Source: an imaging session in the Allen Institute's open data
# Strangers, twins and one dissenter: 299 inputs to dendrites in mouse visual cortex

Two synapses in this recording sit on different branches, yet they behave almost as one. When the same moving pattern is shown again and again, they respond strongly together on one showing and fail together on the next. They stand out because almost every other pair of distant inputs behaves like a pair of strangers, even when both prefer the same stimulus. Elsewhere, one spine is highly active in the gaps between patterns and goes quiet for every pattern shown.

These exceptions sit in a crowd of sharply tuned inputs that disagree about which direction of motion matters and about when to be active. Kept apart, they identify the stimulus on 99% of trials. Added together, they say little more than that a stimulus is present.

## The system and the experiment

An excitatory neuron in visual cortex receives thousands of synapses, mostly on dendritic spines. Each releases glutamate according to the firing of another neuron, in the local circuit, the thalamus or a distant cortical area. A fluorescent glutamate sensor on the dendrite shows these messages before the cell combines them. Current sensors can detect single vesicles in the living brain (Aggarwal et al., 2025, Nature Methods).

The animal was a three-month-old male wild-type mouse, injected in the left visual cortex four weeks earlier. A SLAP2 two-photon microscope scanned two fields at once, about 105 times per second. Field 1 held two long stretches of spiny dendrite with 158 active sites. Field 2 held four shorter pieces with 141. I call each site an input, although some must blend or split neighbouring synapses.

The records do not name the sensor, the cell type or the depth. The brief, spine-sized flashes and the purpose of the project point to a glutamate sensor on pyramidal neurons, probably in primary visual cortex. The branches may belong to one neuron, but that is not established, and no cell body's output was available.

For 19 minutes the mouse viewed gratings drifting in eight directions, each lasting 2 s and separated by about 1 s (2.6 s after every ninth trial). Each direction appeared 40 times, as did a ninth condition that behaved as a blank. The mouse had a wheel and mostly sat still. Stimulus times come from a light sensor on the screen. Signals are given as the percentage rise above each site's resting fluorescence, and differences between them as percentage points.

## Nearly every input is tuned, and branches mix all preferences

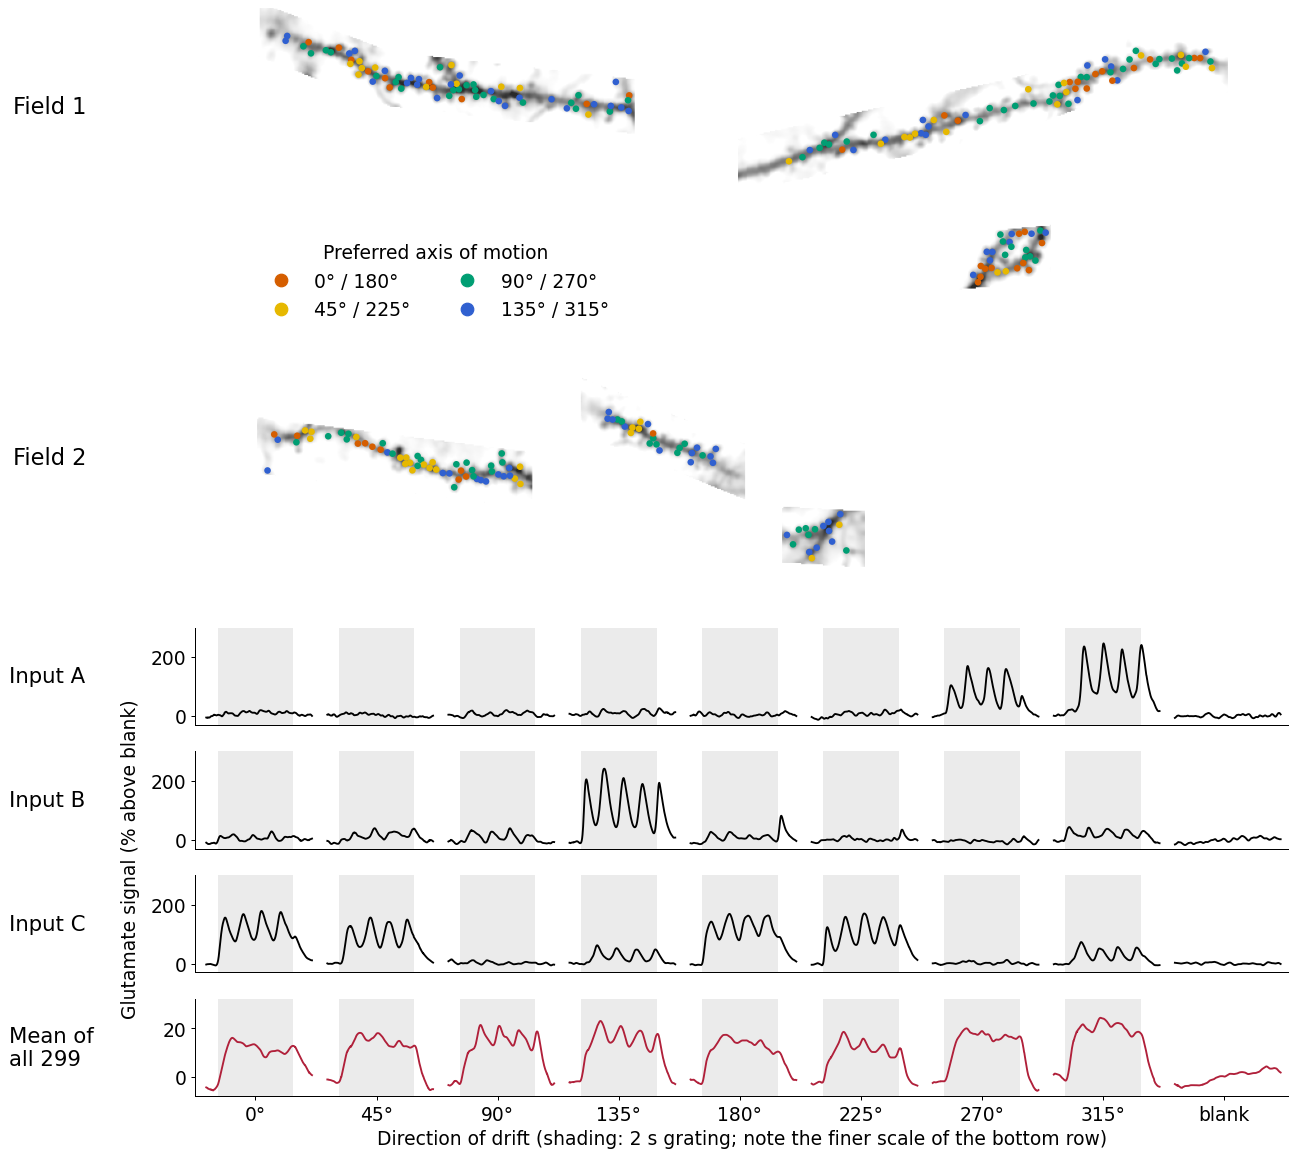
Of the 299 inputs, 282 (94%) distinguished between directions, and 271 of these were clearly excited by at least one. Sites were detected by their activity, so these fractions leave out silent synapses. The three inputs in the figure are among the strongest.

The typical excited input rose 35 points above its blank level for its best direction, measured on trials not used to choose that direction. Turning the grating by 45° cut the response to about a third, and turning it by 90° cut it to a fifth. Reversing the motion left 47%. Just over half of these inputs (53%) responded at least twice as strongly to one direction as to its opposite. Tuning repeated well between alternate trials (median correlation 0.93) and largely held from the first quarter of the session to the last (0.77), while responses shrank by 17%.

Immediate neighbours had similar tuning (correlation 0.58), but the similarity vanished within a few sites. At two to four times the usual spacing between neighbours it was 0.04, the same as for shuffled positions. Shared moment-to-moment fluctuations faded over the same distance. Glutamate or light spreading between adjacent sites would produce this pattern, as would one axon contacting both. Yet the third of neighbours that shared the least fluctuation were still alike (0.54), so tiny clusters of like-tuned synapses remain possible.

The session gives no evidence that a stretch of dendrite collects a single orientation. This agrees with earlier work in mouse visual cortex, where inputs with different preferences are intermingled (summarised by Aggarwal et al., 2025). Each input probably inherits its tuning from the neuron that sends it.

## The sum keeps only a modest bias

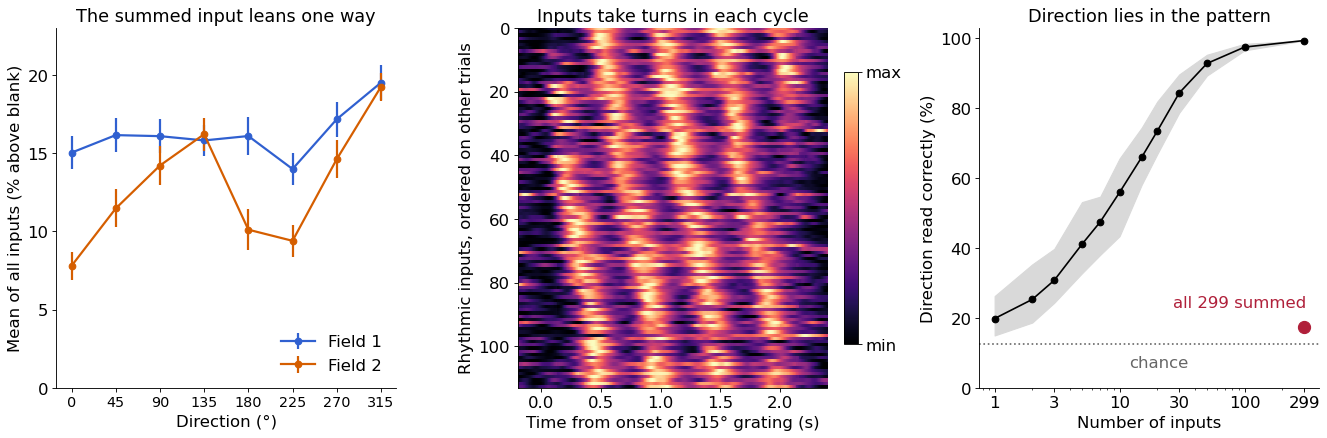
Every direction excited these dendrites. Averaged over all inputs, the response ranged from 11.6 points at 0° to 19.4 points at 315°, so the worst grating delivered 60% as much as the best. On a scale from 0 (no orientation preference) to 1 (one orientation only), the typical input scored 0.35 and the sum scored 0.10.

That remainder is more than chance. Randomly assigned preferences would have given 0.03, and the bias survived when only well-separated inputs were counted (p about 0.03). Two neighbouring axes of motion, 90°/270° and 135°/315°, were preferred by 65% of the excited inputs. Even so, inputs that preferred 315° supplied only 42% of the response to it. The rest came from inputs that preferred something else.

Both fields peaked at 315°, but field 2 carried most of the bias (left panel). Its best direction gave 2.5 times the response of its worst, against 1.4 times in field 1. One long branch in field 1, with 82 inputs, had no detectable net preference at all. It is tempting to see two kinds of dendrite here, but the difference between fields was not reliable among well-separated inputs (p about 0.13).

Cortical neurons with similar responses are known to connect preferentially (Ding et al., 2025, Nature), which could create such a tilt, as could a preference shared by the surrounding cortex. If these branches feed one cell, my guess is that it prefers the 135°/315° axis. To be sharply tuned, it would need a firing threshold, inhibition or unequal synaptic strengths to discard the large untuned share. Glutamate signals do not reveal those strengths.

## Inputs keep the beat of the grating, and the beats mostly cancel

Most inputs pulsed twice per second, presumably once for each passing stripe. At their best direction, 237 of the 271 excited inputs (87%) held a consistent timing within this cycle from trial to trial. Only 2% appeared to do so during blanks. The typical swing above and below the mean was 53% of the mean response, and the slow decay of the signal must make this an underestimate. Such pulsing is the mark of neurons that care where the light and dark stripes fall, such as cortical simple cells and thalamic relay cells.

The inputs did not pulse together. For the 315° grating their peaks were spread over the whole half-second cycle (middle panel). The summed rhythm was only 10% of what it would have been had they all peaked at once. The strongest stimulus thus arrived as a nearly steady stream built from rhythmic parts.

Cancellation was less complete at 90°, 135° and 225°. There, 29–33% of the rhythm survived, against 7% expected from random timing. The direction that delivered the most glutamate was therefore not the one that delivered it most synchronously.

The probable cause of the spread is that the sending neurons view slightly different places, or prefer opposite contrasts, so a stripe reaches each at a different moment. Pooling such inputs is the classical recipe for a complex cell, which responds to a grating wherever its stripes lie. The ingredients are present here, although the recording cannot show whether the receiving cell uses them that way.

## Fifty inputs are enough to name the direction

On a single trial, one randomly chosen input identified the direction 20% of the time, against 12.5% by chance (right panel, tested on held-out trials). Ten inputs reached 56%, thirty reached 84% and fifty reached 93%. All 299 together were right on 318 of 320 trials. Each of the three longest stretches of dendrite, with 58 to 82 inputs, reached 92–95% alone.

The plain sum of all 299 scored 17.5%, no better than a single input. Six sums, one for each piece of dendrite, scored 43%, no better than six random groups (48%). Nearly all the information lies in which synapses are active.

The pattern formed quickly. A brief snapshot of all inputs was at chance before the grating, 80% correct about 100 ms after onset and 92% correct at 200 ms. Half a second after the grating ended, accuracy had fallen to 27%. The signals are smoothed over tens of milliseconds, so these times are approximate.

Adding inputs helps so much because their errors are largely their own. For distant pairs, trial-to-trial variations in response had a median correlation of only 0.06. A single branch thus receives enough to distinguish all eight directions, far more than its total excitation expresses.

## A few distant inputs are twins

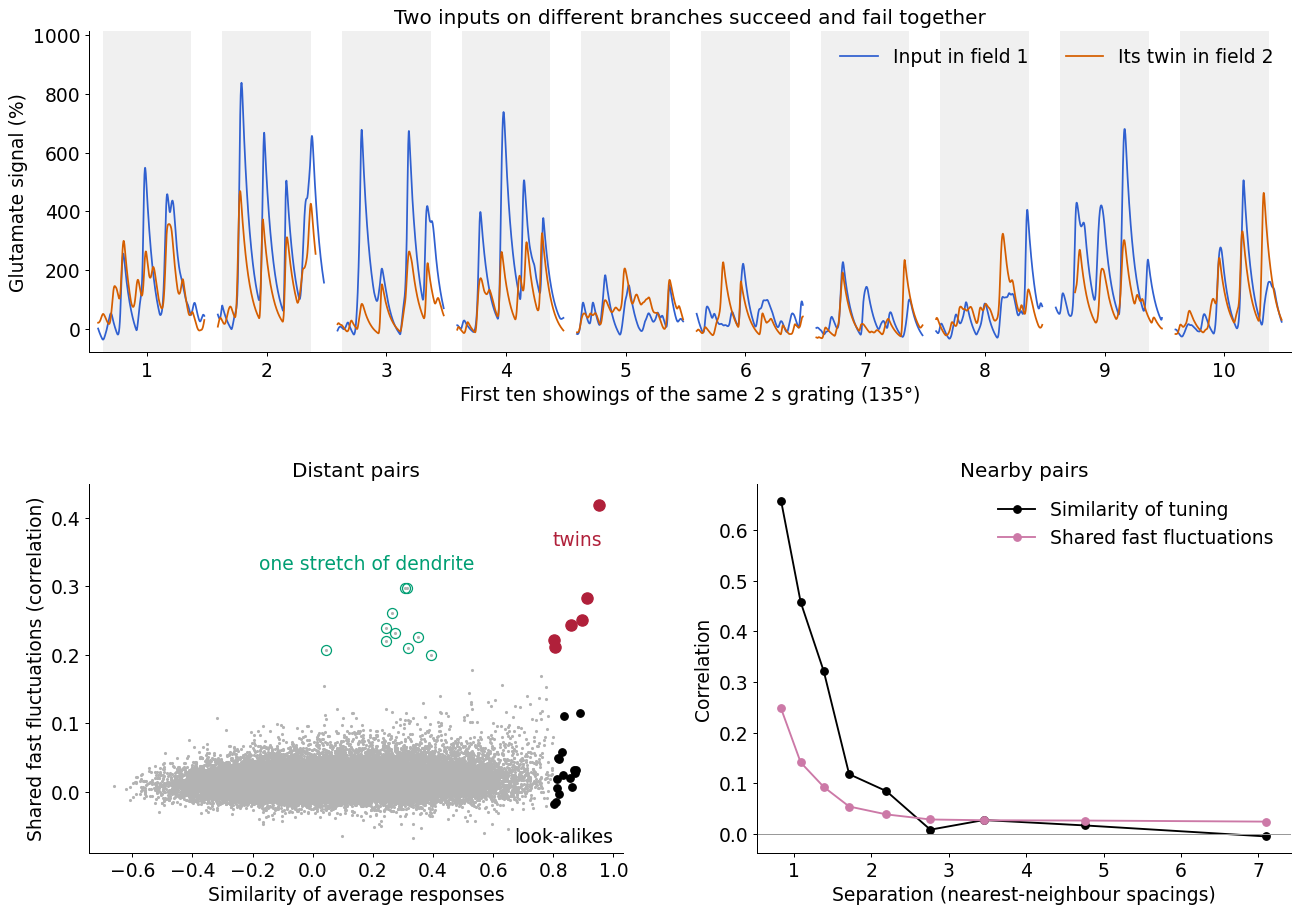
The session contains 43,100 distant pairs, meaning pairs in different fields or more than about four spacings apart. Unlike those of close neighbours (lower right panel), their fast fluctuations around the average response, measured in 50 ms steps, were almost unrelated (median correlation 0.014).

The pair in the top panel is the great exception. One member lies in each field. Their average responses matched in both tuning and timing (correlation 0.95). Their trial-to-trial variations correlated at 0.87, and their fast fluctuations at 0.42. The fast coupling was the same in both halves of the session, and no pair exceeded 0.06 when trials were shuffled.

Liking the same stimulus does not explain this. Twenty-two distant pairs had nearly identical average responses (correlation above 0.8). Sixteen were mere look-alikes, with trial-to-trial correlations between −0.17 and 0.19. The other six had correlations of 0.50 to 0.87. These six formed three small families, two of which spanned both fields. They comprise eight sites, two of them adjacent and perhaps one synapse. I drew these limits after seeing the data, and weaker cases lie in between.

Nor does the strongest pair simply follow the animal's state. Its trial-to-trial correlation was 0.85 when the mouse was still, and 0.76 after allowing for fluctuations shared across the other inputs. Another 34 distant pairs, with less similar responses, also exceeded 0.5, but typically fell to about 0.2 after that allowance. The strongest pair is not one spine seen twice: the surrounding branches differ in shape, and the twins' neighbours were uncorrelated (0.01).

The simplest explanation is that one presynaptic neuron makes both synapses, so both receive the same spikes. Electron microscopy shows that cortical neurons can be joined by several synapses, and that such pairs tend to have more similar responses (Ding et al., 2025). Shared parentage remains an inference here. Two tightly coupled neurons could give the same result, as could boutons of a labelled axon passing beside the dendrites.

Two observations call for caution. The strongest pair's fast coupling fell to 0.11 during blanks and was absent in 28 s recorded before the gratings began, although a mostly silent parent cell would account for that. Also, ten pairs along one stretch of dendrite shared fast fluctuations (0.20–0.30) despite having different average responses (green circles). They may pick up one axon running alongside the branch, or a local optical disturbance.

## Some inputs signal by falling silent

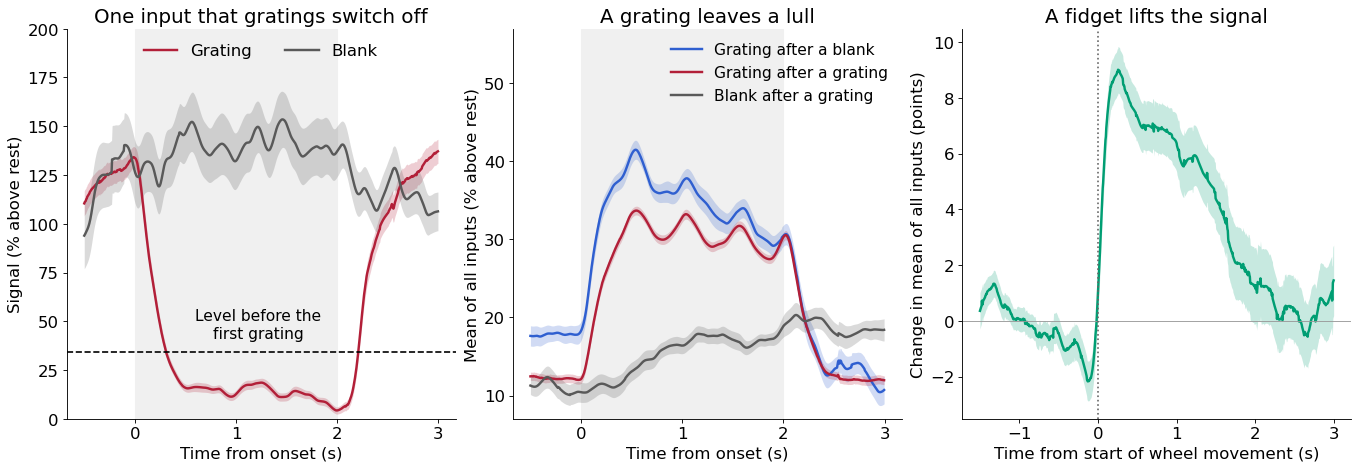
One spine in field 2 did the reverse of the crowd (left panel). Its signal averaged 139% above rest during blanks and only 19% during gratings. All eight directions suppressed it, by 102 to 135 points. It fell halfway within about 175 ms of grating onset and recovered halfway about 290 ms after the grating ended. The effect was the same when the mouse was still, and in both halves of the session.

Given one blank trial and one grating trial, this single input ranked them correctly 96% of the time. The mean of all 299 inputs managed 98%. Its behaviour resembles that of suppressed-by-contrast neurons, a known class in the retina, thalamus and cortex that fire to a uniform field and pause for patterns. In the 28 s before the first grating, however, it was active only in bursts and averaged 34% (dashed line). Much of its activity during blanks may therefore be a rebound from the preceding gratings.

Only four inputs were clearly suppressed by gratings overall, all of them in field 2. Selective suppression was more common. Forty-nine inputs (16%) fell below their blank level for at least one direction, typically by 15 points, and 38 of these were excited by another direction. They made up 26% of field 2 and 8% of field 1. Of 35 cases of suppression picked out in half the trials, 34 kept their sign in the other half. The shallower dips could be optical: about 20 inputs would remain if gratings dimmed the tissue by 4.5%, a possibility raised below.

If the sensor reports glutamate, the deeper dips are withdrawals of excitation. They probably arise when an otherwise active sending neuron is inhibited by a stimulus it does not prefer.

## Each grating leaves a brief, unselective lull

Just under a second after a grating ended, the mean signal stood at 12%. After nearly four seconds without a grating it stood at 18% (middle panel). Recovery took two to three seconds. A grating that followed a blank therefore reached a level 8.0 ± 1.3 points higher in its first half-second than one that followed another grating (mean ± standard error). About two-thirds of that advantage was already present before onset, and it was no longer reliable in the grating's last second.

The obvious explanation, that busy synapses run short of vesicles, fits the lull poorly. An input's lull was 5.0 points after its best direction and 5.9 points after a grating at right angles, which drove it far less. The level between gratings thus fell regardless of how hard an input had just worked.

A brief drop in activity across the surrounding network would do this. So would a 4.5% dimming of the tissue, for example from increased blood flow, and such dimming could account for the slightly lower rate of detectable flashes during the lull. It would have to be patchy, since the lull ranged from 2 to 11 points across the six pieces of dendrite. The lull is clear, but its neural share is uncertain.

Responses to the next grating hint at real adaptation. The direction-specific part of the early response was 15 ± 5% larger after a blank, more than dimming predicts. It was also 15 ± 5% weaker after the reverse grating, which drives many of the same inputs, than after one at right angles.

## A fidget is worth half a grating

The mouse made 89 clear wheel movements after at least two seconds of stillness. Most were twitches, with a median length of 0.27 s. The mean signal rose by 7.2 ± 0.8 points over the following second, beyond what the stimulus predicted (right panel). That is half the average response to a grating, 14.6 points. The rise peaked at 0.2 s, had halved by about 1.4 s and appeared in both fields.

Inputs did not share it equally. On the 59 trials with appreciable movement, about 90 inputs were reliably higher and, allowing for slow drift, only a handful were lower. The size of an input's change was unrelated to the size of its visual response. The boost was additive, about 7 points both at an input's best direction and at right angles to it, and the direction-specific pattern did not reliably grow. Direction could still be read on 96% of grating trials with movement. Movement does not create the tuning, since 273 inputs remained tuned on still trials alone.

Locomotion is known to change responses in both the visual thalamus and the cortex (Aydın et al., 2018, Nature Communications). A short burst of arousal acting on those sources is the likely cause here. The rise outlasted even the brief twitches, which argues against a simple jolt of the image. Without a record of the pupil or of focus, however, eye movements and slower tissue shifts remain possible contributors.

## What the receiving neuron is left with

In this one mouse, a twitch shifted the summed signal by about 7 points, and the preceding grating shifted it by about 6. The whole difference between the best and worst directions was about 8. Unless those shifts are optical, total glutamate on these branches is an ambiguous guide to what the mouse sees, while the pattern across synapses is nearly unambiguous. My guess is that a neuron with such inputs owes its selectivity largely to how it weights them and to inhibition that cancels their common swings. A few presynaptic partners with several synapses each, as the twins suggest if these branches belong to one cell, would be one way to give chosen inputs more weight.

